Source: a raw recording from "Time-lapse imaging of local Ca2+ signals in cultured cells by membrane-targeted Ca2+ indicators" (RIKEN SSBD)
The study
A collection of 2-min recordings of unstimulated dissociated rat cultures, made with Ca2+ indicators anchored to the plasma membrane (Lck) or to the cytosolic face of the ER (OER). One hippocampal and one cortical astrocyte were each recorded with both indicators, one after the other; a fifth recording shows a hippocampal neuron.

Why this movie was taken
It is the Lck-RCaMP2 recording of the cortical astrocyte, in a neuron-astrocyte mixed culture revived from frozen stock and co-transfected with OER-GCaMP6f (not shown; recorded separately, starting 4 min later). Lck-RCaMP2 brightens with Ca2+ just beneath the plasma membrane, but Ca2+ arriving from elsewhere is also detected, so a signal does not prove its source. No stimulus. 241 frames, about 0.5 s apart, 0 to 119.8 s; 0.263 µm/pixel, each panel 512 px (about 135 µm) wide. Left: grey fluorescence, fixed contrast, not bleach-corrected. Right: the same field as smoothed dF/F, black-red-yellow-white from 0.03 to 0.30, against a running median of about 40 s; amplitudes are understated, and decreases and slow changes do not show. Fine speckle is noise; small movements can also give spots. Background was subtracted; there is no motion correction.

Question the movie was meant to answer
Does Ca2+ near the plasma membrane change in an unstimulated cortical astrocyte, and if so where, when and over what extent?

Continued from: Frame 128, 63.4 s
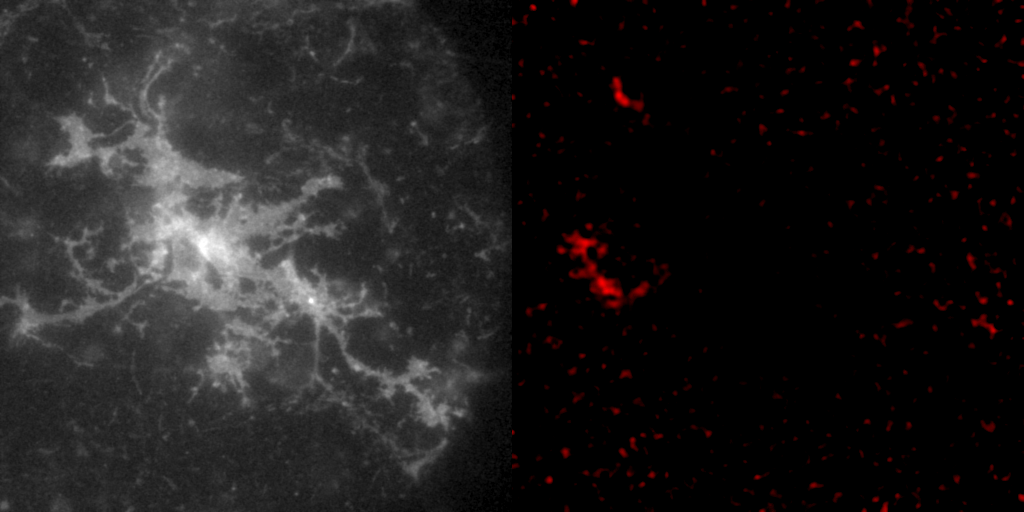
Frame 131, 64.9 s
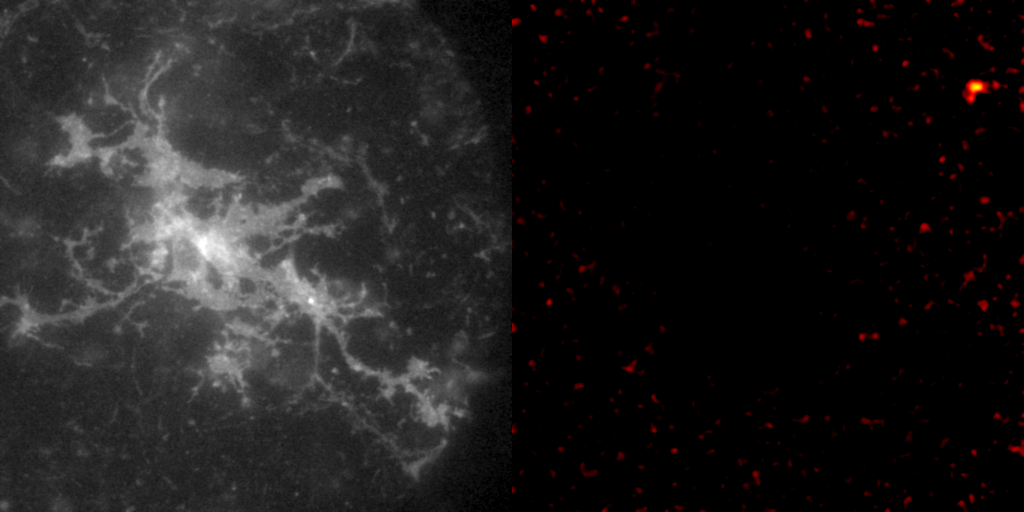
The astrocyte finishes clearing Ca2+ from the hooked process and the upper twig, leaving its soma and main branches without a clear event. The twig is at noise level by 63.9 s. The hook then keeps only weak remnants along its shaft and outer twigs, breaks into specks at 64.4 s and is indistinguishable from noise at 64.9 s. The somatic end goes first, continuing the order already seen. With no second pulse, supply has probably stopped throughout the hook, and extrusion and possibly ER uptake finish the job within about 2.5 s of the peak. The fade before 2.0 s took similarly little time, although RCaMP2's own Ca2+ release may set part of that pace.

At 64.9 s a bright patch about 5 µm wide appears far beyond the main arbor, over dim, granular material. It lies within about 3 µm of flashes at 10.5 and 24.0 s, and this recurrence makes Ca2+ in part of a neighbouring cell likelier than noise. Dim membrane still inflates dF/F and moving debris could mimic it, so it should not be counted as activity of this astrocyte.

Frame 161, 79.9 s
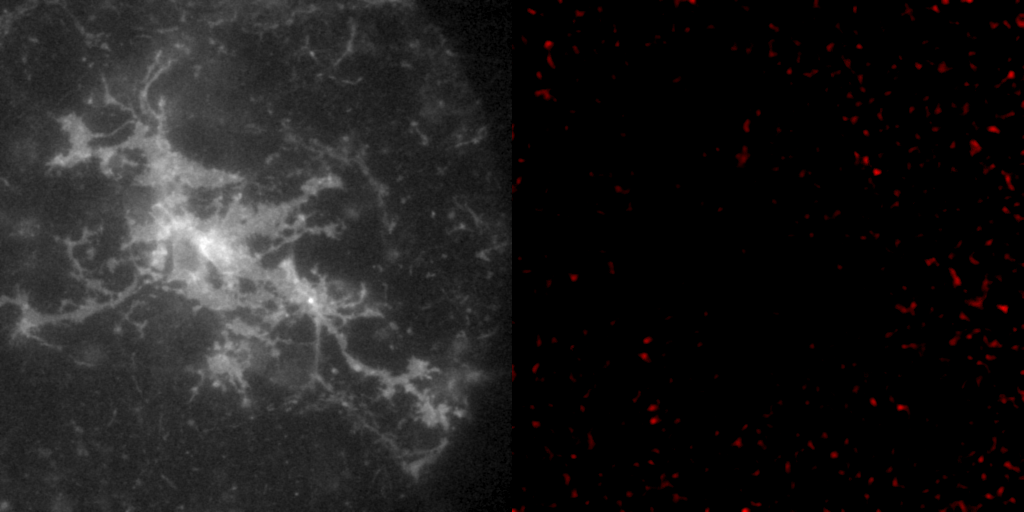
The astrocyte settles after its busy spell but still fires three separate sites, each for about 1-2 s. At 68.4-68.9 s Ca2+ near the membrane rises weakly over about 9 by 7 µm of the middle of the left-hand branch. At 70.9 s the outer half of the hooked process is active along about 13 µm, some 19 µm from the branch patch, and fades by 72.4 s. This is about 7 s after the hook's large event cleared, and only the outer part responds, so the hook need not fire as a unit; part of it may still be recovering.

At 77.4 s the outer half of the thin side process between the upper and lower branches is high over about 13 by 5 µm. It begins faintly at 76.9 s and is near noise by 78.9 s. The strongest point is within a micrometre of where the same process fired at 29.0 s, and the footprint is similar, so this is a reused site with a long gap of about 48 s. The soma and neighbouring branches stay quiet, so a local source is again likely, by entry or by release.

No site is clearly active from 73 to 76 s. The distant patch from 64.9 s is gone by 67.4 s. A faint patch beside the upper branch at 79.9 s is unconfirmed.

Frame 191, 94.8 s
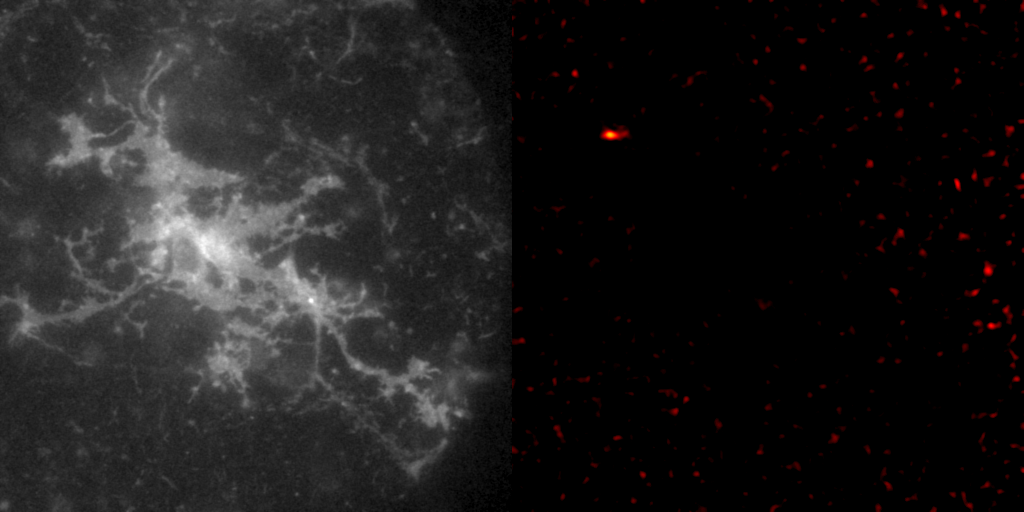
The astrocyte fires the fine processes beside the tuft once more, then shows brief rises elsewhere. Ca2+ rises at 80.9 s at the end farther from the soma, over about 9 by 7 µm, dims by 81.9 s, then appears at the somatic end at 82.4 s and fills about 21 µm by 83.4 s. A broken trace remains at 84.9 s and little is left by 85.4 s. The start point and somaward order match the events near 29.5, 46.4 and 56.4 s. Since the first stretch was fading as the next lit up, channels were probably recruited in sequence, or a second source opened. The gaps between onsets here are about 17, 10 and 24 s, so no regular clock is apparent.

As that signal weakens, weak signal shows in the middle of the left-hand branch at 83.9 s and a patch about 10 µm long on its inner part at 84.9 s. The membrane between sites is quiet, so a wave is unlikely.

After a lull, a small rise about 7 by 4 µm appears on the soma's lower flank at 93.8 s. At 94.8 s a thin process linking the upper branch to its left tuft is strongly active over about 8 by 3 µm. It lies about 10 µm from the twig active near 61 s, so this is a new site; slight movement cannot be excluded. A spot below the left branch at 92.3 s remains unconfirmed.

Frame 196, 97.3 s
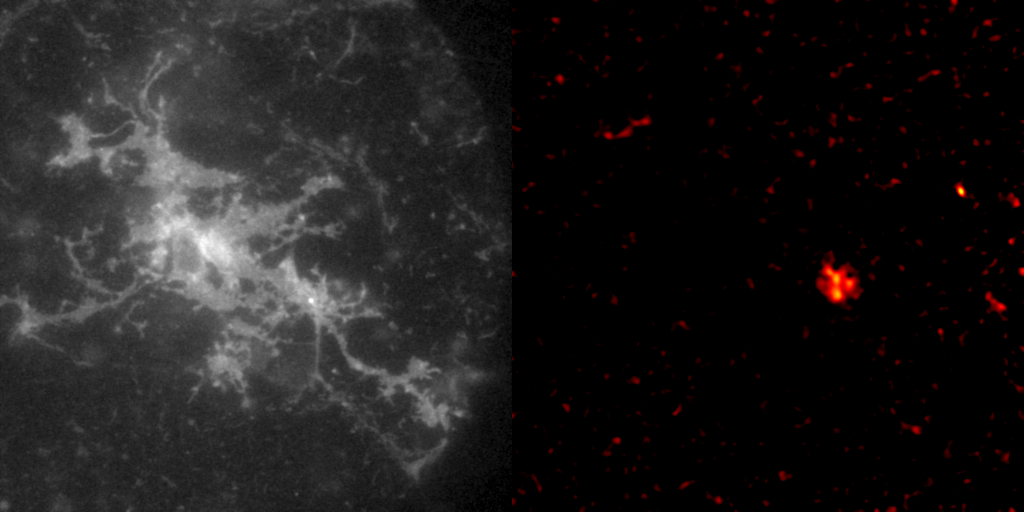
The astrocyte reactivates the cluster of short side processes beside the lower-branch knot, next to or overlapping the site that fired near 3.5 s. The cluster is at noise level at 96.3 s, but by 96.8 s Ca2+ is high across about 10-11 µm, so it rose within one frame interval. Two hot points a few micrometres apart suggest several channel clusters opening nearly together, by entry or ER release. By 97.3 s the hottest points have dimmed slightly while the lobed footprint reaches about 1-2 µm farther up. That could be redistribution from the core or modest further recruitment; the soma and the rest of the lower branch remain quiet.

The thin process leading to the left tuft fades to a trace by 96.3 s, then shows a weaker signal along about 12 µm at 97.3 s, reaching farther toward the upper branch than the 94.8 s event did. Clearance followed by a longer footprint suggests renewed supply, although slight movement cannot be excluded. Some 70 µm of largely quiet membrane separates the two sites, so a connecting wave is unlikely.

A small spot beyond the main arbor persists throughout and strengthens by 97.3 s; it may be another cell or debris.

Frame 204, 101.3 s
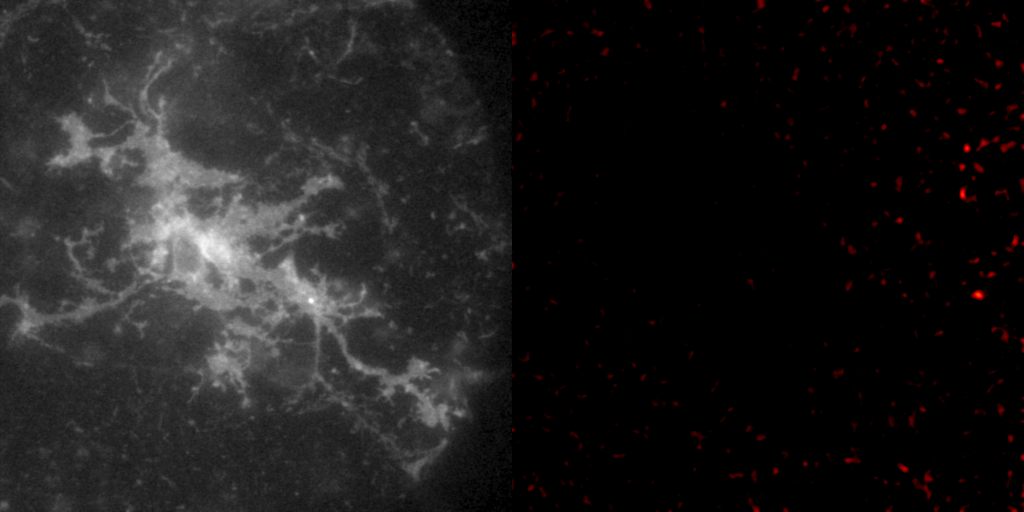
The astrocyte shuts down the Ca2+ event beside the lower-branch knot within about 2.5 s of its onset, and no other clear rise follows. The whole cluster of short processes dims together by 97.8 s, keeping nearly the same footprint except that the small upward extension is lost. A broken trace remains at 98.8 s, and the site is at noise by 99.8 s. No front leaves the patch, so the extension was at most brief recruitment or redistribution. Supply probably stopped across the cluster almost at once, leaving pumps, exchangers and possibly ER uptake to clear it. The early event near this knot lasted about 5 s with a second pulse. The shorter duration now suggests that renewed release or entry, rather than slow clearance, prolonged that one.

The thin process to the left tuft breaks up at 97.8 s and is silent by 98.8 s.

The tiny spot beyond the arbor flickers in place throughout, outlasting most of the astrocyte's events. Debris or dim-membrane noise is now likelier than a Ca2+ event.

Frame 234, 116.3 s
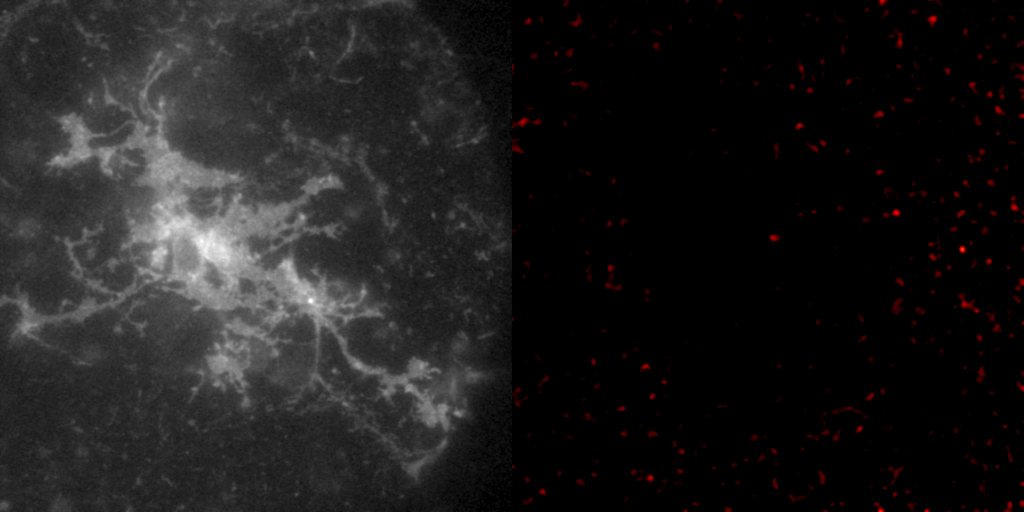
After a quiet stretch, the astrocyte first makes a brief rise in a fine twig below the left-hand branch at 107.8 s, then activates two sites together: the thin process linking the upper branch to its left tuft, and the outer part of the left-hand branch. Both appear at 108.8 s, weaken at 109.3-109.8 s, return more strongly at 110.8 s and are gone by 112.8 s. The connecting process last fired about 11 s earlier, so it can evidently recover within that time, by refilled stores or repeated entry.

On the left branch, the first pulse is a patch about 9 µm long. From 110.3 s the signal reaches into the branching far end, and at 110.8 s it covers about 13 by 11 µm with its centre some 7 µm nearer the tip. Dilution would not strengthen it, so further channels were probably recruited outward, away from the soma.

The sites lie nearly 50 µm apart with no visible bridge, yet their two pulses coincide to within a frame or so. A wave is unlikely, and shared input, perhaps from a neuron contacting both, fits better than for earlier pairs; one such match could still be chance.

A faint spot about 3 µm wide beside the soma recurs, with small shifts, from about 113.8 s. It may be a small Ca2+ rise or a moving vesicle.

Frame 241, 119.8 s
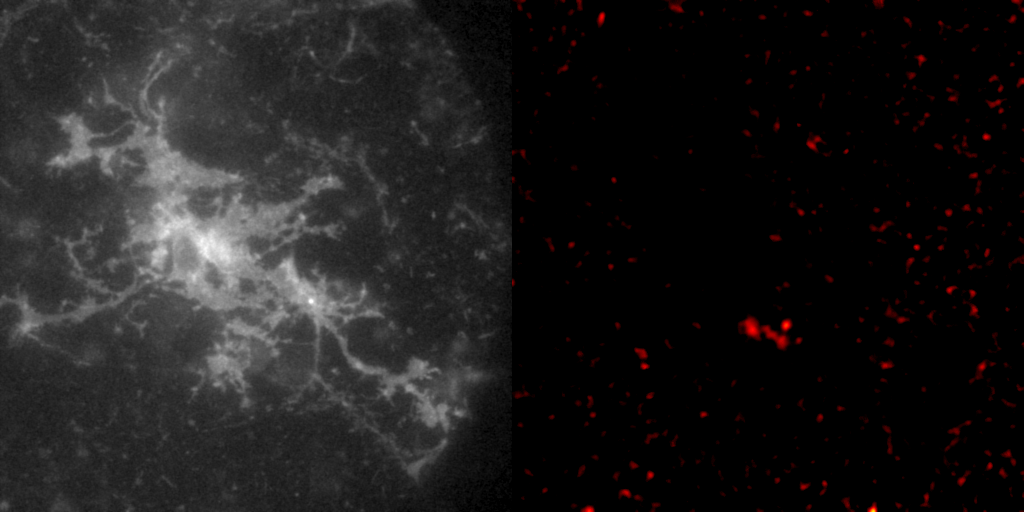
The astrocyte ends the recording by firing the fine processes beside the tuft again, roughly 35 s after the last clear event there. The site is quiet at 117.8 s. Ca2+ is up in a spot about 4 µm wide by 118.8 s, extends as a weaker trail at 119.3 s, and by 119.8 s is strongest about 9 µm nearer the soma. A side twig has also risen. Dilution would not leave the new end strongest, so channels were probably recruited along the process. The start point and somaward order repeat those of the four earlier events here, which makes a fixed local arrangement likely. Its end is unseen.

A short side process off the knot shows a faint trace at 117.8 s, peaks at 118.3 s over about 9 by 4 µm, and is near noise by 119.3 s. Quiet membrane separates the sites, so shared input or coincidence is likelier than a wave.

The spot beside the soma flickers with small shifts and stays unconfirmed. Over two minutes, near-membrane Ca2+ rose in brief, local, irregular events, many at reused sites, never cell-wide; entry versus release remains open.

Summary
The astrocyte keeps near-membrane Ca2+ low and raises it in brief, local bursts, mostly in fine processes and at branch bases. Local channels, by entry or by release from ER or mitochondria, probably supply each burst; pumps, exchangers and perhaps ER uptake then clear it, usually within 1-5 s.

- 0-18.5 s: the hooked process, upper-branch base, lower-branch knot (two pulses, 3.5 to about 9 s), a twig (12.0 s) and the lower-branch tuft (15.0 s) fire in turn, then weakly the upper branch (17-18.5 s).
- 19-26 s: no clear event in this cell.
- 29-33 s: a thin somatic process, the tuft-side processes and the lower-branch tip are active.
- 41-64 s: the lower-branch base, outer hook, a small side process and the tuft-side processes fire, then (53.9 s on) the knot, the tuft-side processes, the left-branch base (58.9 s), the whole hook (62.4 s) and an upper twig.
- 68-99 s: the left branch, outer hook, thin somatic process, tuft-side processes, an upper connecting process and the knot's side processes fire.
- 107.8-119.8 s: a fine twig, a paired double rise in the connecting process and left-branch end, a knot side process, then the tuft-side processes again.

Signals sometimes extend 10-35 µm, but no cell-wide wave appears.

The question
Yes: near-membrane Ca2+ changes without added stimulus. The movie answers this clearly for brief rises, but only partly overall. Their sites are scattered over fine processes, branch bases, the lower-branch tuft and its tip, many reused, and most active areas measure about 4-25 µm, with the hook reaching about 35 µm along its curve. The hook (0.0, 44.4, 62.4, 70.9 s), knot (3.5-8.5 and 96.8 s), lower-branch tuft (15.0 s), tip (30.4 s), left-branch base (58.9-60.4 s) and tuft-side processes (five events) show this best. Onset can take under 0.5 s, with irregular timing. Slow changes, decreases and true amplitudes remain hidden, and entry cannot be separated from release. In the separate ER-face recording of this cell, begun 4 min later, Ca2+ rose at the left-branch base, along the left branch and at the lower-branch base, places that also fire here. ER lies close enough to matter there, but recordings made at different times cannot show that it supplied these events.

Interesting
1. A reused site with a consistent direction. The tuft-side processes fire at 29.5, 46.4, 56.4, 80.9 and 118.8 s. Each event starts at the same spot and reaches the end nearer the soma, about 9-10 µm away, 1-1.5 s later, without entering the soma's centre. A fixed chain of channel clusters, or a synapse at the starting end, could do this. In hippocampal astrocytes in vivo, some events likewise start in distal processes and decay before the cell body (PMC11089000), on a slower scale. Reuse and direction are well supported; the mechanism is not. Faster imaging, then IP3-receptor block or removal of external Ca2+, would test it. In other work, removing the main IP3 receptor reduces but does not abolish such events (PMC8533159).

2. Distant sites active nearly together. The connecting process and left-branch end, nearly 50 µm apart, share two pulses (108.8 and 110.8 s); looser pairs occur near 30, 46, 61-62 and 118.5 s. Shared neuronal input is possible, but with so many events chance pairs are expected; confidence is low to moderate. Longer recordings with time-shuffled controls, neuronal imaging, and tetrodotoxin or receptor blockers would help.

3. Events that stop short of the soma's centre. At 58.9-59.4 s Ca2+ spreads from the left branch to the soma's flank, yet the centre stays quiet. Larger volume, buffering or sparse channels could limit spread, but stacked membrane may mask it. The quietness is moderately certain, the cause unknown. Focal Ca2+ uncaging with confocal imaging would separate these.

